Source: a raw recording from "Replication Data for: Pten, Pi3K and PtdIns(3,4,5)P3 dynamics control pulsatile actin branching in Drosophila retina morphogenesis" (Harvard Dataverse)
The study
The authors film living Drosophila retinas (pupal, inferred; exact age not recorded) by confocal microscopy, mostly one projected stack a minute for about an hour. Wild-type eyes are compared with pten3, Pi3K21B and Rac1 Rac2 mutant eyes, Rac1 overexpression and Pi3K-CAAX clones, using reporters of junctions, F-actin, myosin II, Abi, PIP3, Rac1, Pi3K and Pten. Pi3K makes PIP3; Pten removes it.

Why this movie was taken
It is one of the wild-type F-actin recordings in that collection, to be compared with the altered genotypes. Single grey panel: Utrophin::GFP, which labels F-actin. The eye is seen face-on. In general, each ommatidium shows four cone cells inside two primary pigment cells, surrounded by lattice cells and bristles. 60 frames, 60 s apart, 0 to 59 min; these are frames 1-60 of the acquisition. No stimulus is recorded. Stated scale 0.106 µm per pixel; whether this holds after downscaling is unclear. Stacks were z-aligned, Gaussian-smoothed and z-projected, so depth is lost; contrast is fixed, gamma 0.8. The eye is curved and the slab thin: dark bands, changing visible area and fading can reflect focus drift or bleaching, and whole-field jumps are probably stage, focus or animal movement.

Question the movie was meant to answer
How, if at all, do the level and distribution of F-actin and the shapes of cells change over an hour in a wild-type retina, and in which cells or contacts?

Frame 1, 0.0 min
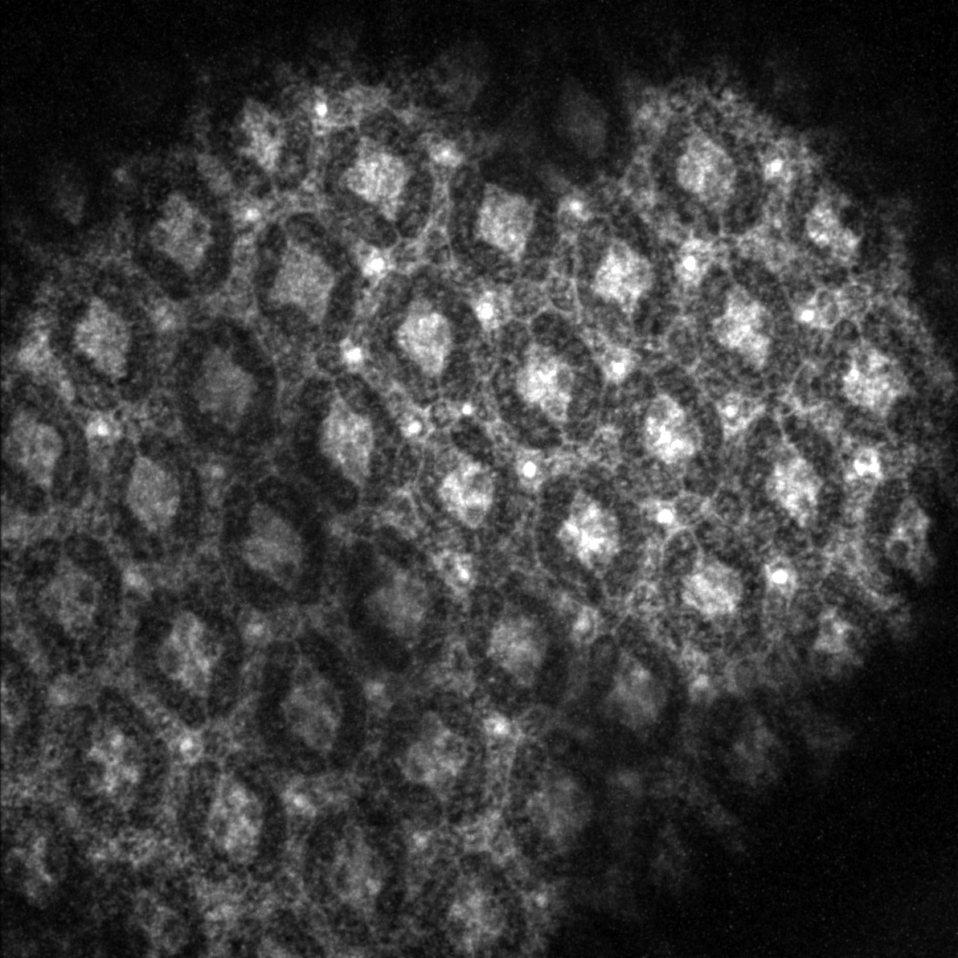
This pupal fly eye is an epithelium already sorted into repeating ommatidia, and its F-actin is spread very unequally among cell types. Utrophin::GFP, which binds F-actin, is densest over the central cone-cell clusters, whose mottled, roughly diamond-shaped patches suggest a web across the apical surfaces, perhaps with microvilli, rather than junctional actin alone. The two primary pigment cells enclosing each cluster form a dim ring, so they hold much less labelled actin at this depth. Between ommatidia, lattice cells carry an intermediate meshwork with fine lines at some cell contacts, and compact bright spots at lattice corners are probably actin-rich bristle cells.

In other epithelia, and in other work on this eye, branched actin pushes contacts outward while actomyosin pulls them shorter, so cell shape reflects their balance. Pi3K and Pten, by setting PIP3, can feed into this through Rac1 and the Abi-containing WAVE complex. This unperturbed recording asks how much actin and contacts fluctuate on their own, as the baseline for the mutants.

For now the primary cells and clusters look fully assembled, while the lattice is still in places broad and irregular. One frame cannot show whether contacts are pulsing, and the dimmer ommatidia probably lie off the focal slab on the curved eye.

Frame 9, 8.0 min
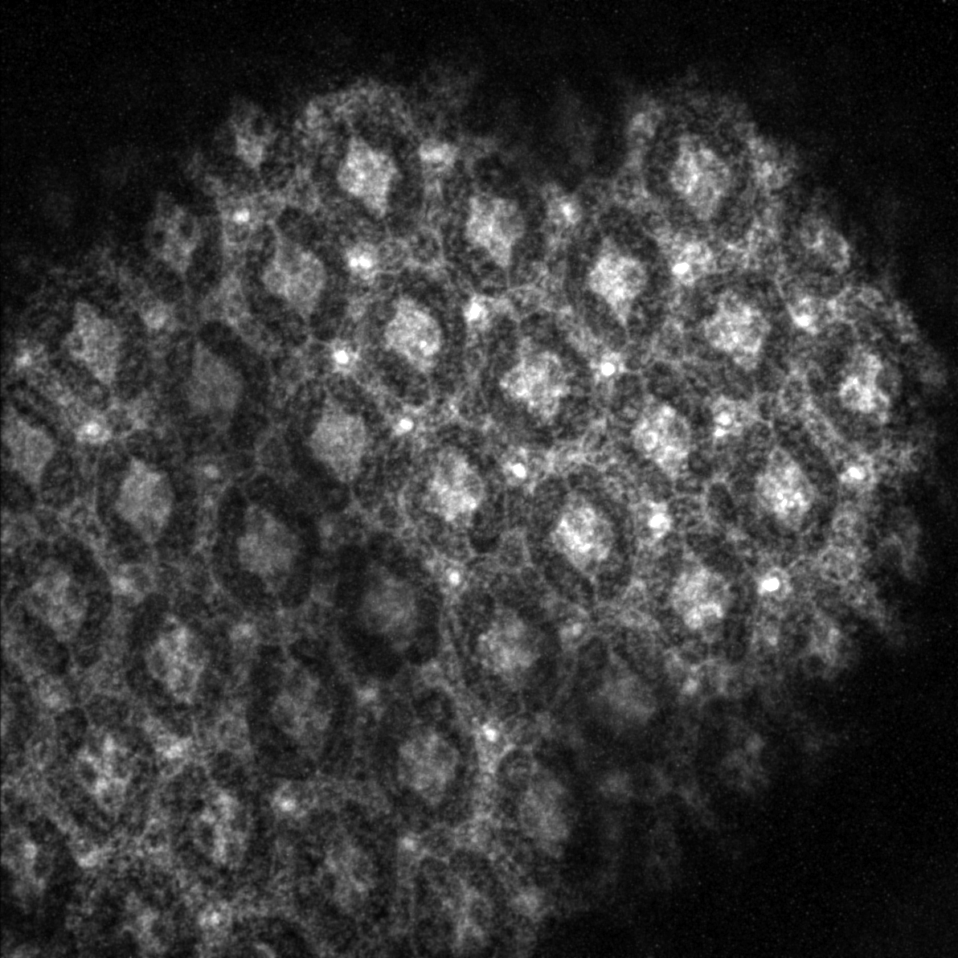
Over eight minutes the retina keeps its architecture while the actin inside its cells reorganises. The same cone clusters keep their primary-cell surrounds and bristle neighbours, with no clear neighbour exchange, so turnover of the network probably outpaces any change in tissue pattern. Within individual cone clusters, the densest F-actin patches appear in different places from minute to minute and some outlines shift between diamond and more pointed or lobed forms, without a shared direction. This fits local assembly and disassembly of an apical web, though small depth changes could contribute.

The lattice meshwork also rearranges: fine contact lines appear and fade between frames, as expected if actin is recruited transiently. One-minute sampling of a projection cannot tell such pulses from contacts slipping out of the slab. Most bristle-associated spots persist, suggesting more stable actin bundles. Primary cells remain actin-poor, with shifting faint mottling. Dimming is strongest in rim ommatidia, so it probably reflects focus rather than actin loss.

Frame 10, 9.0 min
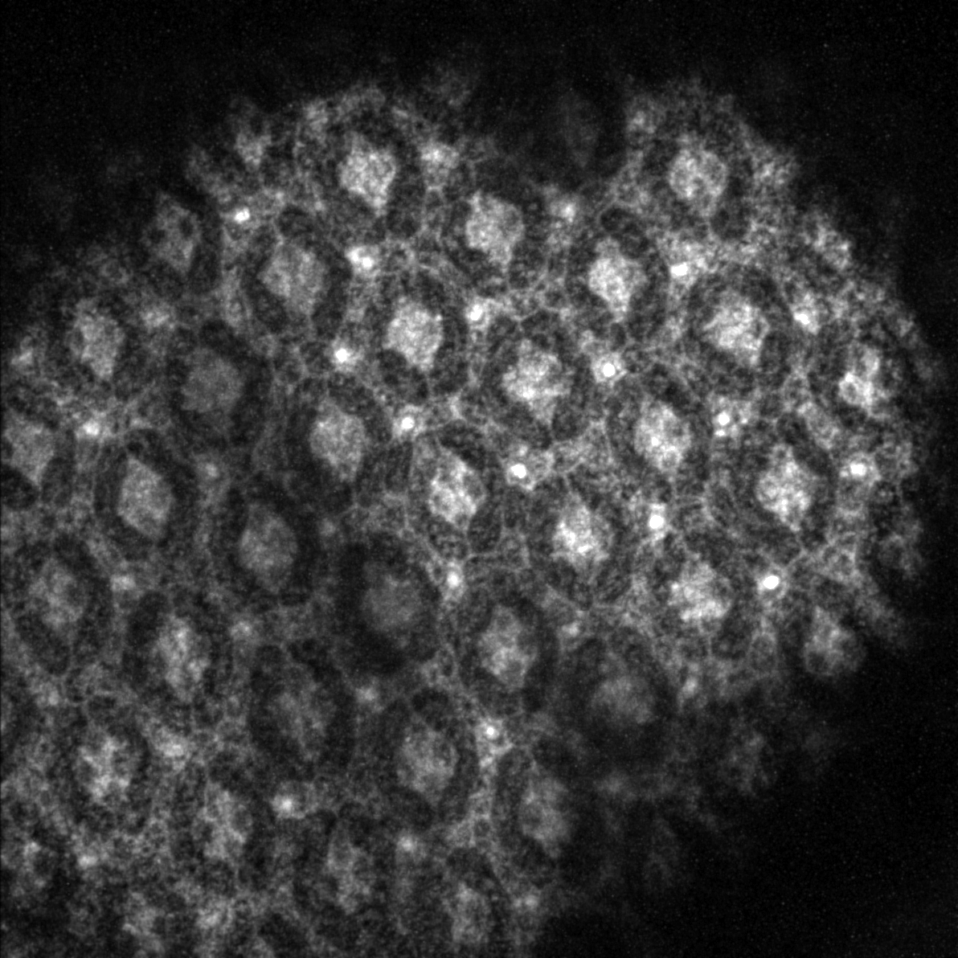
The retina holds its architecture over this minute while the fine actin inside its cells is rearranged, so much of the pattern probably turns over about as fast as the one-minute sampling, or faster. In one central cone cluster, a small ring of dense F-actin gives way to a compact spot. In a neighbouring cluster, a bright arc spreads into a more even web. The clusters do not brighten or change shape together, which suggests local assembly and disassembly rather than a shared signal. Elsewhere, branched actin networks renew within seconds to tens of seconds, so individual patches cannot be followed reliably here.

The bristle-associated foci keep their positions, including a closely spaced pair, as expected if crosslinked bundles are seen nearly end-on. Some lattice contacts look sharper and others fainter, but one step cannot establish a pulse. One rim ommatidium becomes brighter, supporting focus rather than actin loss as the cause of dimming there.

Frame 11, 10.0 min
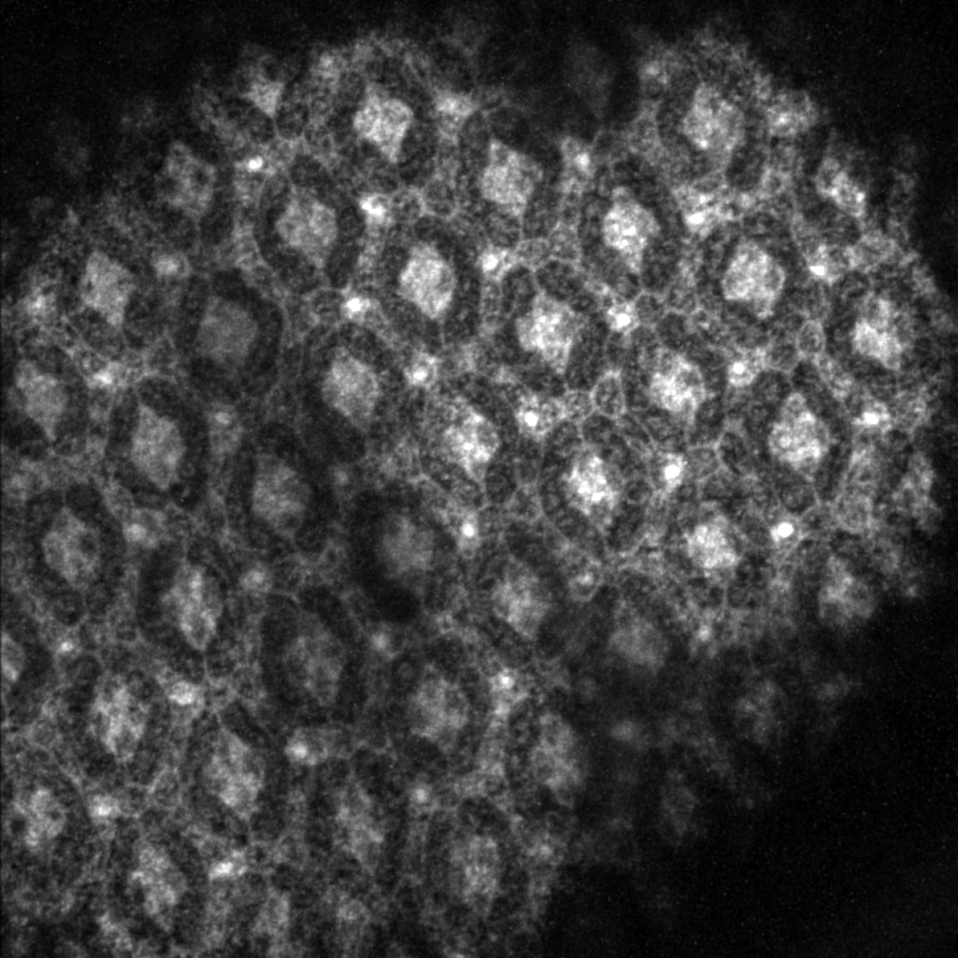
The retina moves as one sheet over this minute: cone clusters, primary cells and bristle foci all shift together by about 0.4 of an ommatidial spacing while keeping their arrangement. No cell is pulling on its neighbours to do this; the animal or stage probably moved. The focal slab also changed at the curved edge, because several rim ommatidia on different sides brighten by roughly 10 to 30% at once while most interior ones change by only a few per cent.

In the interior, the actin at cell borders is no sharper overall than a minute ago, so the jump did not bring the junctions into view there. Individual borders still change. One small polygonal lattice cell beside a bristle is now fully outlined by F-actin; it was outlined at 7 minutes too and lost definition by 9. Because that cell switches without a tissue-wide change, local recruitment of contact actin, or a small change of its apical area, is at least as likely as a depth effect.

Cone clusters remain actin-rich and primary cells actin-poor, so that contrast survives the shift. Brightness changes across this step in rim ommatidia should not be counted as actin assembly.

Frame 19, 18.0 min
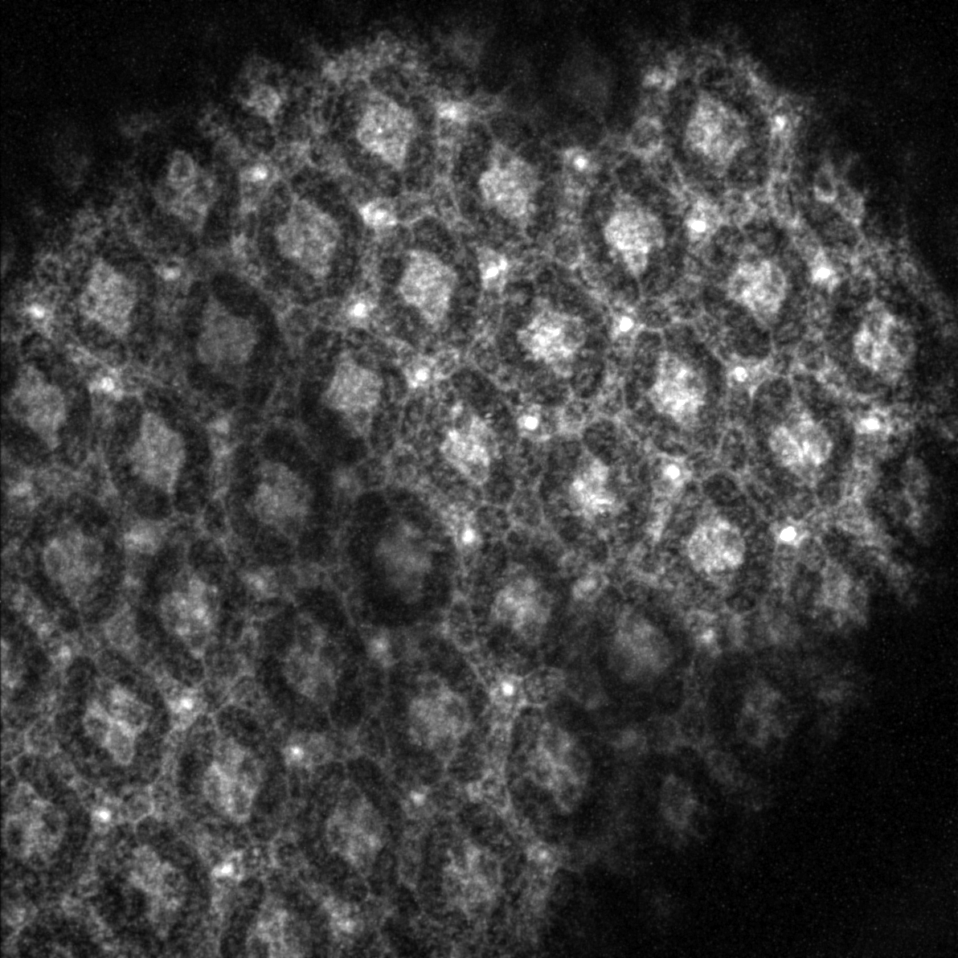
Across these eight minutes the wild-type retina keeps its cell arrangement while F-actin is redistributed inside cells and along lattice contacts, with no steady gain or loss. The small lattice cell beside a bristle, outlined at 10 minutes, loses part of its outline at 12, regains it around 13 to 15 and is indistinct again by 18. Borders elsewhere sharpen at other times, and the sheet itself stays almost still, so a shared change of slab does not explain this. Contact actin, or the cell's apical area, probably fluctuates locally over a few minutes, as expected from the oscillating junctional actomyosin described for lattice cells in other work [PMC12848579].

Several cone clusters toward the rim become less uniform: one opens actin-poor gaps within its web, and others show lobes separated by darker gaps, probably individual cone cells. The web may be reorganising, or the slab may now cut below it; the rim location favours some contribution from depth. Most central clusters stay densely filled, bristle foci persist and primary cells remain actin-poor.

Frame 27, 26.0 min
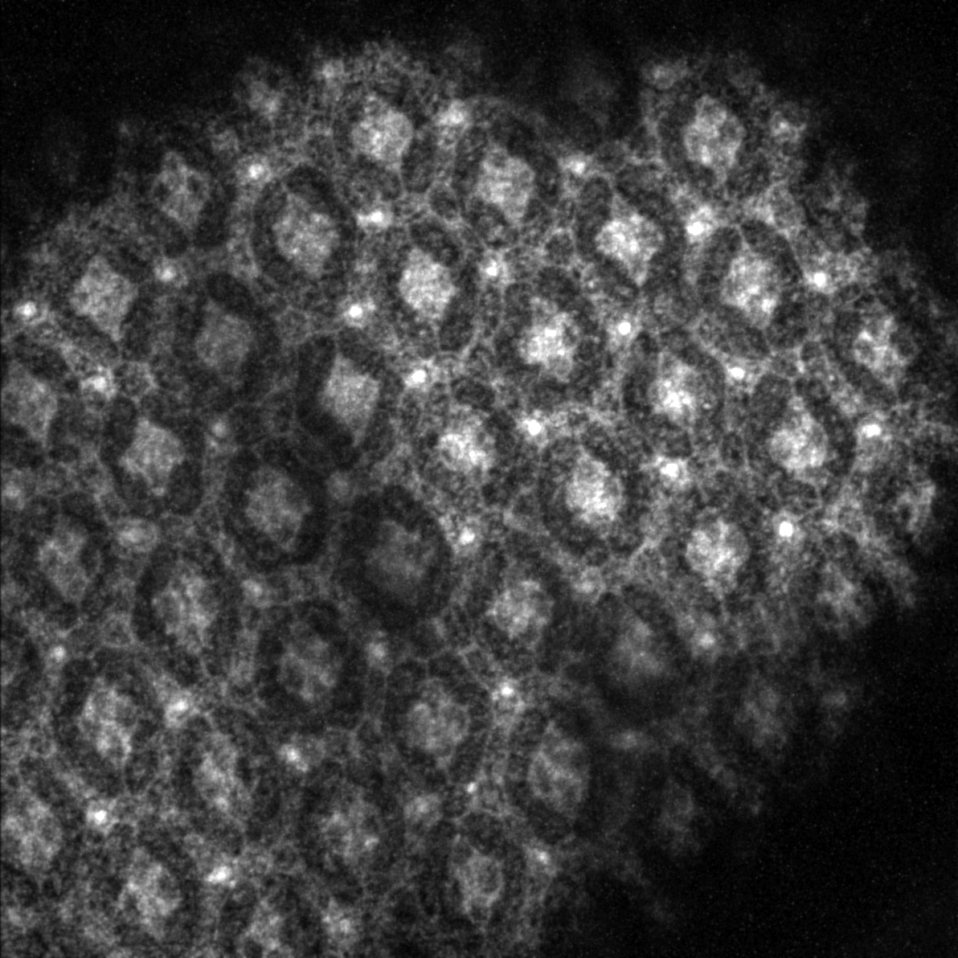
Without any neighbour exchange, individual ommatidia reshape the actin-rich apices of their cone cells, each on its own schedule. One cluster toward the rim is almost round at 18 minutes, lengthens to about 1.5 times its width by 23 to 24, and is still drawn out at 26, longer than one-minute flicker. A neighbouring cluster also lengthens, while others fluctuate about a diamond. Local changes in web tension or branched-actin assembly probably drive this; one projection cannot separate a changed cell outline from redistributed actin.

The primary cells stay actin-poor. Their F-actin and mottling change little across the interior, even where one ring looks better bounded in a single frame, so there is no sign that their sparse apical meshwork is being lost. At one edge of the tissue, by contrast, two ommatidia dim by roughly 15 to 30% in all their cell types together, so that rim is probably slipping out of the slab. Toward the opposite side, a cluster split into four lobes at 18 minutes is now more continuous, so that open state was not progressive actin loss. Lattice contacts still sharpen and blur without a shared trend.

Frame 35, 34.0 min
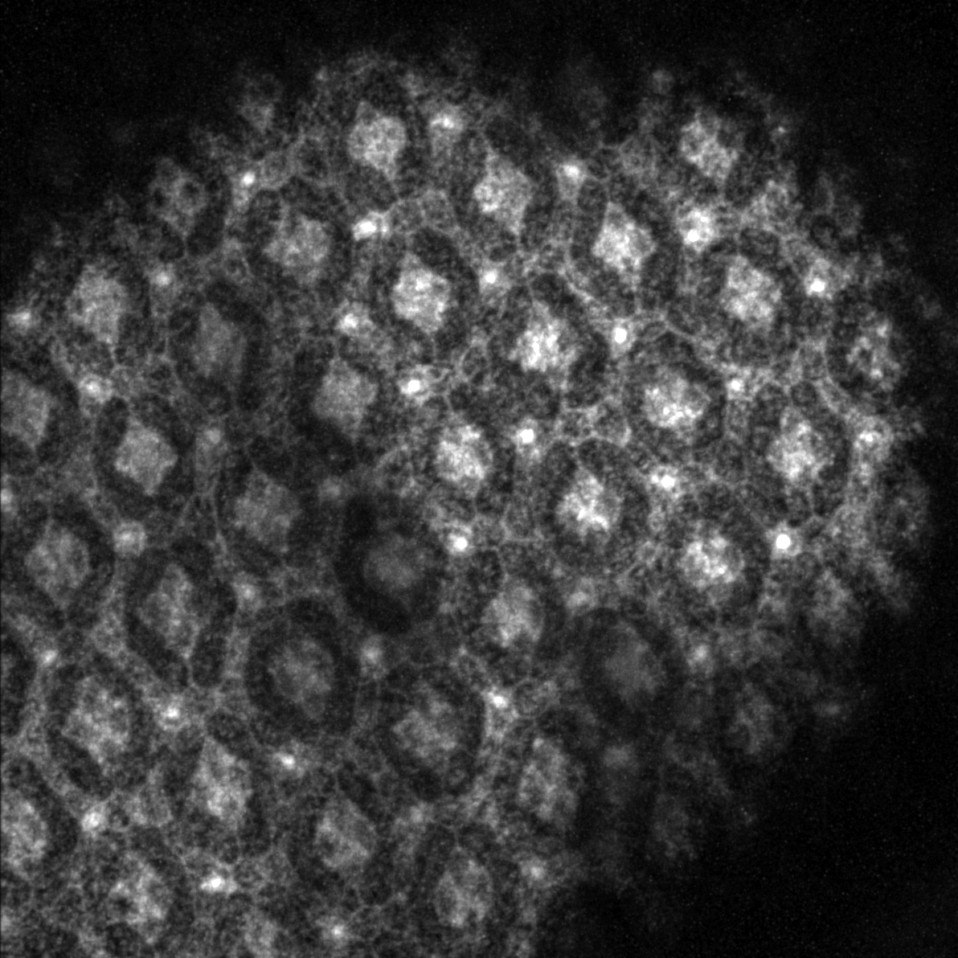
The cone cells keep remodelling their apical actin, and the shape changes prove reversible. The cluster drawn out at 26 minutes is nearly round again by 28 and stays compact to 34. A cluster nearer the rim opens a gap, becomes four-lobed at 31 minutes and is compact again by 34. Such reversals fit local assembly and contraction that push and relax the web rather than progressive reshaping.

In a rim ommatidium, actin-poor openings separated by brighter strands deepen from 27 minutes onward, shifting in form. Its cone cluster loses about a third of its signal over the same minutes, so a slab cutting deeper at the curved edge explains the openings better than thinning of a single web; the strands are then probably actin along cone-cell contacts.

In the lattice, individual contacts still sharpen and blur, but not together: border definition across the interior stays within its usual minute-to-minute scatter. Lattice and cone-cell signal both slip by a few per cent, as slow bleaching or a small depth drift would produce. No clear neighbour exchange occurs, bristle foci persist, and primary cells stay actin-poor. Within the dim band, cone cells, primary cells and bristles are all dim, which argues against cell-type-specific actin loss.

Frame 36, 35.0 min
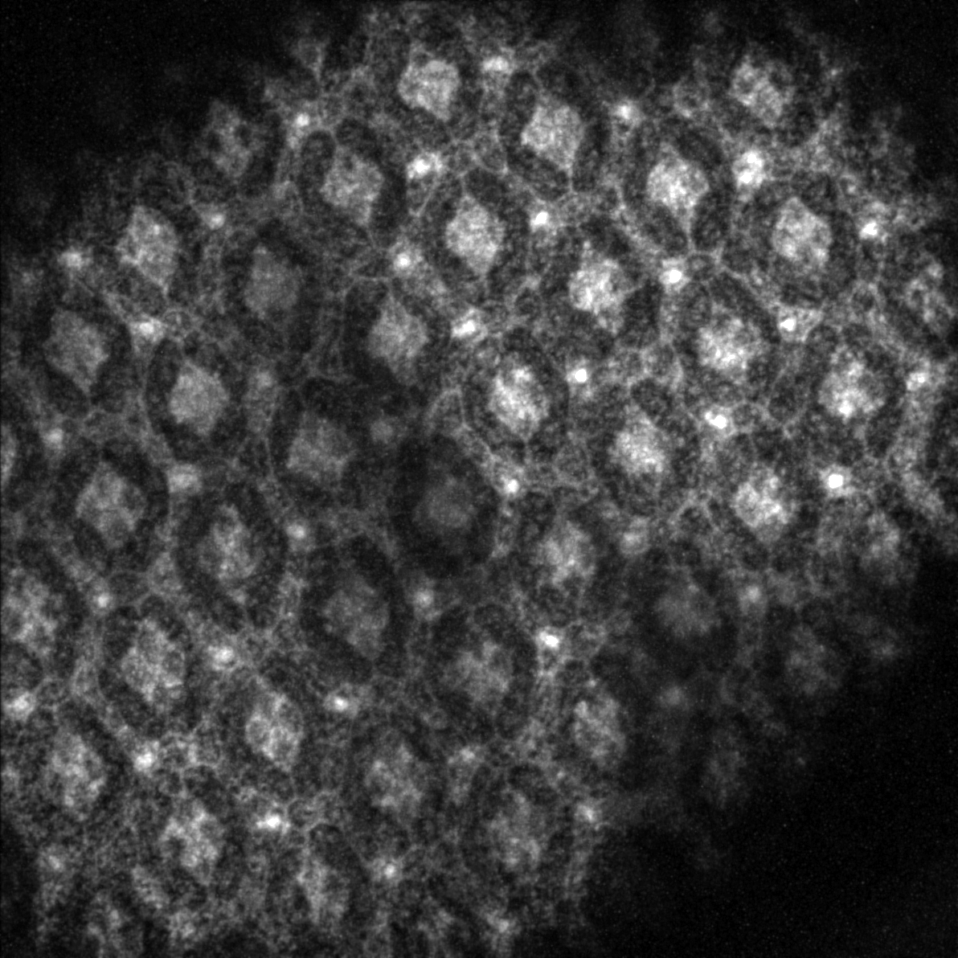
The retina is displaced as an intact sheet. Cone clusters, primary cells and bristle foci move together by more than half an ommatidial spacing, with no clear neighbour exchange, so animal or stage movement explains this better than cell-driven rearrangement.

The cells look much the same once the movement is allowed for. Interior cone clusters, primary cells and lattice keep nearly the same F-actin, and cell borders are no sharper than before, so the slab probably changed little there. In many ommatidia a fine F-actin line runs from each pointed tip of the cone cluster to the lattice, between two actin-poor areas. This is the expected contact between the two primary cells, and it was already present before the jump; its contrast does not change with it. In other work, myosin II is almost twice as dense at this contact as between cone cells [PMC5443664], so it may help hold the cluster's points, although tension is not measured here.

The darkest ommatidia stay dim as they move, so their dimness belongs to the tissue's position in depth, or to something overlying it, rather than to a fixed illumination pattern.

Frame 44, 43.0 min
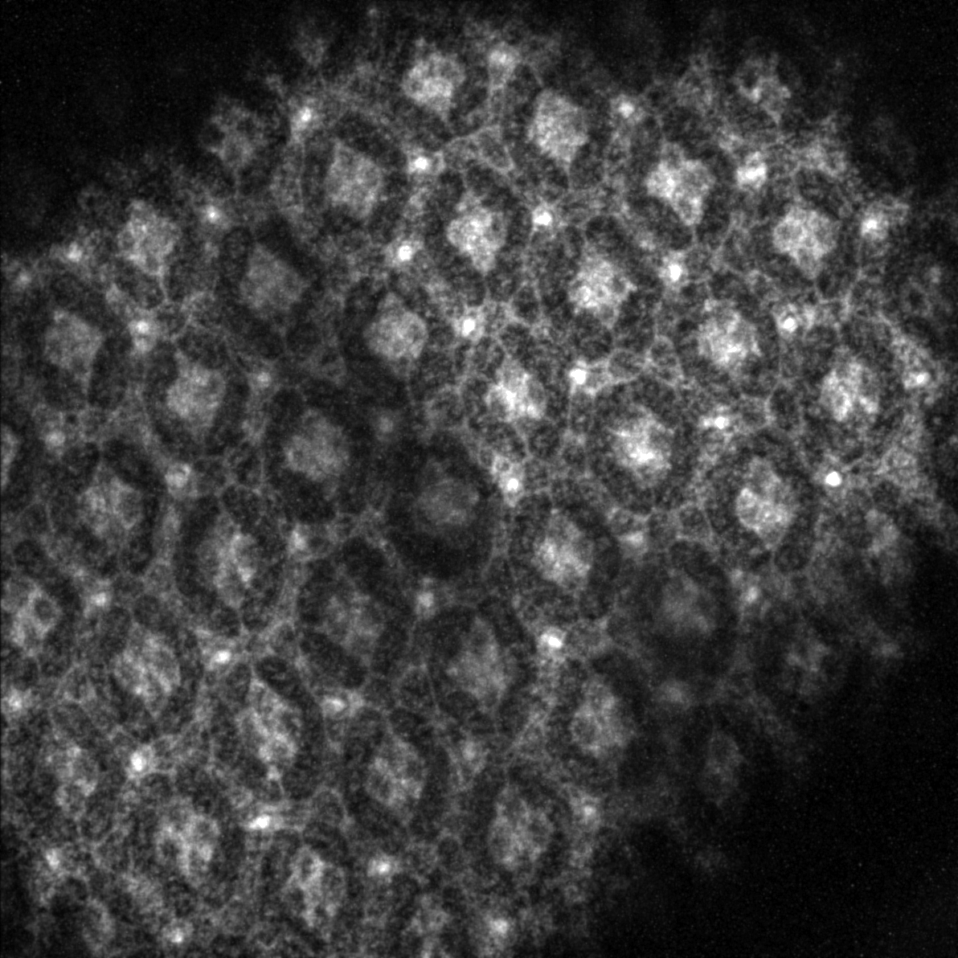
Cone cells again change shape locally while tissue organisation holds. In the brighter part of the eye, a few cone clusters that were oval or drawn to a point at 35 minutes are broader at 43, with four blunt corners. One does this gradually from about 39 minutes, after an oval phase. Elsewhere a cluster becomes longer and narrower, and one rim cluster opens two actin-poor gaps. These opposite changes, which leave the average cluster shape unchanged, fit local shifts in web tension or branched-actin assembly better than a shared signal.

The contact lines between paired primary cells remain visible throughout, as a lasting junction should, with only minute-to-minute variation. In the lattice, a small cell beside one bristle gains a clearer and somewhat wider actin outline between about 40 and 43 minutes, while a contact elsewhere blurs; that could be local recruitment or a passing expansion of its apex. Primary cells show no consistent gain or loss.

At one edge of the tissue two ommatidia lose roughly a quarter to a third of their signal, probably as that side sinks out of the slab. Interior actin is nearly level, bristle foci persist, and no clear neighbour exchange occurs.

